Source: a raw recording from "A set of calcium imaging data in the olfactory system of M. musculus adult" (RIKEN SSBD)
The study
The authors use in vivo two-photon GCaMP imaging in adult mice to record olfactory sensory neurons, their axon terminals in glomeruli, and mitral/tufted cells, comparing activity during nasal airflow and during odors at several dilutions.

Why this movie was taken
It is one of many trials pairing an odor (guaiacol or acetophenone) with periodic or continuous airflow. Here: mitral/tufted cells (dendrites in glomeruli, inferred), GCaMP variant not recorded, guaiacol 1:1000, one artificial sniff per 0.6 s; odor and airflow are inferred from file labels, the airflow also from the series' signals. No stimulus or breathing trace exists; odor onset at about 54 s is inferred from other trials, and offset is unknown. Both panels show the same 509 x 24 µm strip (0.66 µm per pixel). Top: fluorescence, gray, fixed contrast. Bottom: dF/F against the mean of 47-52 s (black no change, red +30%, yellow +80%, white +150% or more, blue -25%, cyan -50%), blurred by 4 µm, detector offset not subtracted. 207 frames, 0.106 s apart, each the mean of 3 scans, 47.0-68.8 s of a 76 s recording. No motion or bleaching correction. Not chosen for content; it may be uneventful.

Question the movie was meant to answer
Does the calcium signal change with periodic airflow and with guaiacol, and if so where along the strip, when and in which direction?

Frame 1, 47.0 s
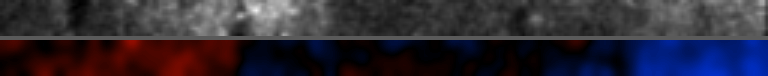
Mitral and tufted cells are the output neurons of the olfactory bulb, and the strip probably crosses their dendritic tufts in several neighbouring glomeruli. Each tuft receives glutamate from sensory axons carrying a single receptor type, while periglomerular and short-axon cells inhibit it locally and between glomeruli. Depolarization and spikes admit calcium, which brightens GCaMP, although buffering and indicator kinetics smooth individual spikes into slower swells. In other work, airflow alone can drive this circuit, partly because sensory neurons are mechanosensitive to a degree that varies with their receptor [PMC13116878], so each artificial sniff every 0.6 s may pace the tufts before any odor arrives. Guaiacol, expected near 54 s, should then excite, suppress or retime particular glomeruli.

At this moment, before the odor, activity already differs by region. Tufts along roughly 150 µm at one end sit modestly above their own 47-52 s mean, those in the last 90 µm at the opposite end sit about a seventh below it, and the middle is near its mean. The fairly abrupt borders suggest glomerular territories. Because that mean includes any sniff peaks, a low value may be a trough between sniffs rather than inhibition; glomeruli at different sniff phases could explain the contrast, as could slow spontaneous drift. The brighter resting patches probably reflect denser or better-labelled neuropil, not necessarily greater activity.

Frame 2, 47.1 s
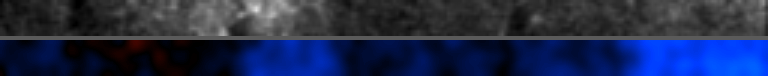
The mitral/tufted tufts are losing calcium signal together, probably as depolarization from the last sniff ends and pumps and exchangers clear calcium from their dendrites. In 0.1 s the tufts that stood above their mean fall back to about baseline or just below. A roughly 60 µm territory beside them drops as a block to about a seventh below its mean, and the far-end tufts sink further, to about a quarter below.

The fall spans the strip, but its depth changes at borders, two of which stay where they were in the previous frame. That favours glomeruli sharing a drive with different strengths or phases: the far end was already low while the opposite end was still high. A drop this fast weakens slow drift as the main explanation. Tissue movement in depth could also dim the strip, though less readily in such sharply bounded blocks. Recovery within the 0.6 s cycle would support sniff pacing; one fall cannot show a rhythm.

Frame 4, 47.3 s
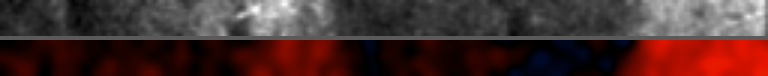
A new wave of excitation reaches the mitral/tufted tufts, probably as the next artificial sniff makes sensory axons release glutamate. The far-end glomerular territory responds first and most strongly: its tufts climb from about a quarter below their mean to slightly above it in 0.1 s, then to about a quarter above it by 47.3 s. The 60 µm territory stays low during that first step and rises only in the second, while the tufts at the opposite end dip slightly further before rebounding weakly.

This order supports glomeruli with different sniff latencies, probably set by receptor sensitivity to airflow, external tufted cell bursting and local inhibition. The tufts just beside the far end only climb back to their mean, so the border seen earlier separates a strong, early drive from one that is weaker or later. Fine texture stays in place as the far end brightens, making tissue movement a poorer explanation. Recovery fits sniff pacing, but repeats must establish the rhythm.

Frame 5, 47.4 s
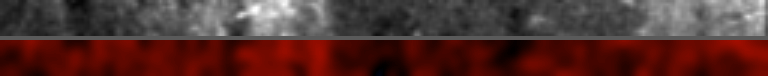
The far-end mitral/tufted tufts are already past their peak while the rest of the strip catches up, so the sniff response looks like a staggered sequence across glomeruli. In 0.1 s the far-end tufts drop from about a quarter above their mean to roughly an eighth above it, losing about a quarter of their climb from the trough. The 60 µm territory holds its rise, and the tufts at the opposite end and beside the far end climb modestly, the last of these to about a tenth above their mean. Their response is therefore later and weaker than that of the far end.

The early tufts probably receive brief, strong sensory input that feedforward inhibition soon cuts short, while others are recruited more slowly. The weak rise elsewhere is nearly uniform, so axial tissue movement or out-of-focus neuropil could contribute to it, although neither readily explains opposite changes across the far-end border.

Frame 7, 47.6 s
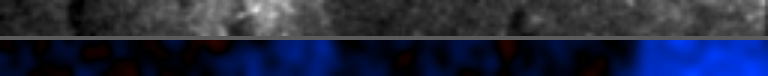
The mitral/tufted tufts now repolarize in the order they were excited, closing a first full cycle. The far-end tufts lead again, crossing just below their mean at 47.5 s while tufts across their border are still raised, and by 47.6 s they sit about a fifth below it. The 60 µm territory follows, losing most of its rise before dropping to about a tenth below its mean. The opposite-end tufts hold their signal one frame longer, then settle near their mean.

The far end is back near its 47.0 s level about one 0.6 s period later, which strengthens sniff pacing and supports reading that first low value as a trough between sniffs. Such deep, quick swings probably reflect brief sensory input, then presynaptic and periglomerular inhibition, with fast calcium extrusion. The staggered fall fits glomerulus-specific timing better than tissue movement, although airflow-locked pulsation could contribute. This is still before the expected odor.

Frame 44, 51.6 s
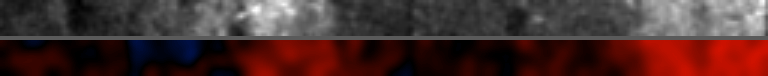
The mitral/tufted tufts keep following the airflow, with no clear step or drift over roughly six or seven sniffs. The far-end tufts still swing from about a quarter below their mean to about a quarter above it and return to their peak every 0.6 s. They jump from trough to well above the mean in 0.1 s but take 0.3-0.4 s to fall, as expected if calcium enters in a brief burst and is then cleared more slowly. In a trial with continuous airflow, the same strip shows no such rhythm, so the pulses of air, rather than heartbeat or the animal's own breathing, probably set it.

The order is fixed. The 60 µm territory peaks about 0.07 s after the far end, the middle and the tufts just across the far-end border about 0.1 s after it, and the inner 100 µm near the opposite end last, at about 0.14 s. The tufts across the border form a separate, late territory about 75 µm wide, peaking at 51.1 s when the far end is already below its mean. This opposition strengthens glomerulus-specific timing over shared movement, and probably reflects different afferent latency or inhibition. The strip therefore holds a stable, staggered rhythm as the odor approaches.

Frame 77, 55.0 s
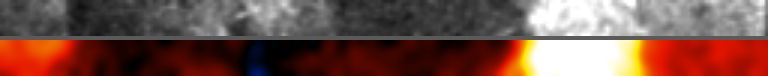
Guaiacol has probably reached the epithelium, and two glomerular territories now add a strong odor response to the airflow rhythm. The sniff near 54.5 s still looks ordinary, with the far end leading and the late territory beside it peaking weakly at 54.7 s. On the next sniff, that late territory leaps from just above its mean to about double it within 0.1 s, then exceeds +150% at 55.0 s, where the display saturates. It now rises with the far end instead of after it, as expected if strong receptor-driven glutamate input brings its tufts to firing sooner. Other trials of this strip, with either odor, also depart from baseline between 54.6 and 55.1 s, which supports odor arrival.

The outermost 45 µm at the opposite end follows more slowly, to about +40%, so the 150 µm region I first described there contains more than one unit. The far end stays within its airflow range, and the 60 µm territory is late or weak, perhaps through lateral inhibition, but one sniff cannot establish suppression. Such selective, sharply bordered brightening argues against movement.

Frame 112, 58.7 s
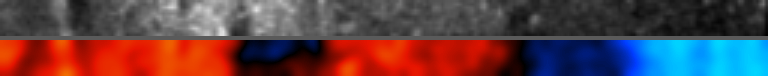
Guaiacol redistributes activity within a few sniffs: one territory bursts and fades, another is silenced, and the middle and inner territories take up the rhythm. The far-end tufts miss their very next pulse after odor onset, fall to about a third below their mean by 56.0 s and 44% below by 57.3 s, under their old troughs and almost without pulse. The late territory fires with each of five sniffs but fades, from off scale on the first two to about +100, +65 and +25%, and ends slightly below its mean.

The inner 100 µm jumps to about +65% at 55.4 s, then swings between about +25 and +50%. The middle is recruited gradually, its peaks reaching about +55% by 58.4 s. Its tufts now peak about 0.2 s later in the cycle than before odor, as the outermost 45 µm, which still pulses on its old beat, falls to baseline. Airflow therefore continues and the silencing is local, as expected if inhibition from periglomerular, short-axon or granule cells, or reduced sensory input, holds these tufts down; relief from inhibition or slower odor drive could have raised the middle. Opposite changes exclude bleaching. Under acetophenone, with the same periodic airflow, the far end keeps pulsing, so its silencing probably depends on guaiacol. The 60 µm territory rose to about +33% on the first odor sniff, then sank back to its mean.

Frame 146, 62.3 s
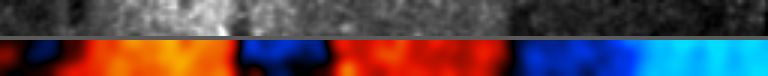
The mitral/tufted tufts of the outermost 45 µm stop pulsing abruptly, probably because guaiacol leaves the nose. They swing between baseline and about +25% until 60.7 s, miss the pulse due near 61.1 s, and stay within a few percent of baseline. In other trials of this strip, strong odor-driven pulses also end close to 61 s, so the odor probably lasted about 6 s.

The rest of the network outlasts it. The inner 100 µm moves from about +40% to about +55% and its pulse narrows from about 25 to 10 points, as expected if its tufts are tonically depolarized or clear calcium slowly. The middle tufts still swell from about +33% to +53% near 61.9 s and subside, so airflow evidently continues. The late territory drops to about a sixth below its mean and the far end to nearly half below, both almost pulseless, while the 60 µm territory slips to just below its mean, its small pulses now in step with the middle. Lateral inhibition from the active tufts could explain these declines, but fading sensory drive would look similar, and strong lateral inhibition reaches most output neurons from only a few glomeruli [PMC6367436]. Local silencing therefore persists after the probable end of the odor.

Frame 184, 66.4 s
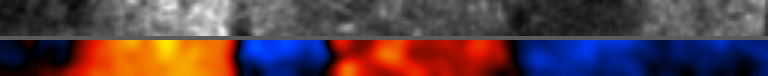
The airflow drive is returning to the far-end mitral/tufted tufts, so their silence was reversible. The recovery is graded: a faint pulse reappears at 64.0-64.1 s, and successive sniffs lift the peak from about 40% below the 47-52 s mean to a third, a fifth and almost none below it by 65.9 s. Over the sniff now in progress the signal climbs from about 40% below the mean to just below it in 0.1 s; the previous one decayed over about 0.4 s, much as before odor. Both trough and peak remain lower than then. Sensory neurons recovering from adaptation, or waning inhibition, could restore these bursts; the first comes about 3 s after the probable odor offset, so odor removal alone does not release them at once.

Recovery is glomerulus-specific. The late territory stays nearly pulseless at about a sixth below its mean. The 60 µm territory has sunk to between a tenth and a fifth below, still with a small pulse in step with the middle. The middle tufts have weakened, their peaks falling from about +50% to +40%, and peak just before the far end fires. The inner 100 µm remains near +55%, so its sustained activity alone cannot explain the far end's earlier silencing. The strip is not simply resetting to its pre-odor state.

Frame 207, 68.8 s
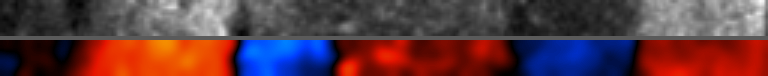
The far-end mitral/tufted tufts have regained nearly their full airflow response. Over the last sniff they run from about 30% below their mean to more than a fifth above it, close to the pre-odor swing. They jump from trough to near peak within 0.1 s, and the previous peak sank again over about 0.3 s, so brief afferent bursts and normal calcium clearance have probably returned. Their silencing was therefore a lasting but reversible change in drive or inhibition, not damage or bleaching.

The network remains reorganized. The middle tufts still peak as the far end bottoms out, but their swing has shrunk to roughly +13 to +28%. The inner 100 µm has eased to about +45%, consistent with a slowly decaying after-response. The late territory stays about a sixth below its mean, but a small pulse of about six points has returned in step with the far end, an early sign of recovery. The 60 µm territory has sunk to more than a fifth below, with little pulse. The late territory's strong burst makes receptor adaptation plausible there; the 60 µm territory's odor rise was brief and much smaller, so persistent inhibition is a reasonable alternative for its slow decline.

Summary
Mitral/tufted tufts combine glutamate from receptor-specific sensory axons with local inhibition, so neighbouring glomeruli can answer the same airflow and odor differently. From 47 to about 54.8 s, the tufts followed the 0.6 s airflow in a fixed, staggered order. The far end led, swinging about a quarter either side of its mean; the 60 µm territory, the middle, the late territory beside the far end and the inner 100 µm near the opposite end peaked 0.07-0.14 s later. At 54.9-55.0 s, probably when guaiacol arrived, the late territory burst beyond +150%, then fired with four more, fading sniffs until about 57.5 s. The inner 100 µm jumped to about +65% at 55.4 s, and the middle joined from about 55.2 s, strengthening until about 60-61 s. The far end missed its next pulse and lay 44% below its mean from about 57.3 s. Near 61 s, probably at odor offset, the outermost 45 µm stopped pulsing, while the inner 100 µm stayed near +55% and the middle declined slowly. The far end's pulses returned stepwise from about 64 s and were nearly full by 68.8 s. Persistent inhibition and reduced sensory drive could both explain the suppression.

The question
Largely answered for calcium. It follows the airflow everywhere, most strongly at the far end, and the rhythm is absent in trials of the same strip with continuous airflow. After about 54.9 s it changes by territory in both directions. It rises in the late territory (to 57.5 s), the outermost 45 µm (to 61 s), the middle and the inner 100 µm, and falls at the far end (55.6 to about 66 s), then in the late territory (from 58 s) and slowly in the 60 µm territory, clearly from about 64 s. Acetophenone trials with the same periodic airflow keep the far end pulsing during odor and raise other territories, so an airflow change is an unlikely cause and the pattern is probably specific to guaiacol. No stimulus trace exists, so onset and offset times are inferred, and there is one periodic guaiacol trial here. Unsubtracted detector offset makes percentages too small.

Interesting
First, the late territory burst, faded over five sniffs, then fell below its mean and lost its pulse while the odor was probably still present. With continuous airflow, its guaiacol response instead lasted to about 61 s. Strong drive may have recruited receptor adaptation or presynaptic inhibition. The sequence is clear, its cause uncertain; imaging the sensory terminals at several dilutions would show whether input fails first.

Second, the far end lost both baseline signal and airflow pulses without an odor burst, then recovered while the inner 100 µm stayed active. With continuous airflow, guaiacol drove a brief burst there before a similar suppression, so these glomeruli are probably not just bystanders. This could be inhibition from particular glomeruli, or guaiacol acting on its sensory neurons. The silencing is clear, its source is not; blocking GABA receptors locally while imaging terminals would separate these.

Third, odor changed timing as well as level. The middle tufts came to peak about 0.2 s later in the cycle than before odor, opposite to the outermost 45 µm, and the inner 100 µm kept a pulse in step with the middle that shrank as its level rose. Glomeruli may encode odor by sniff phase as well as level. I am moderately confident, since slow indicator kinetics could flatten or delay pulses; faster imaging with recorded airflow and varied sniff rates would test it.

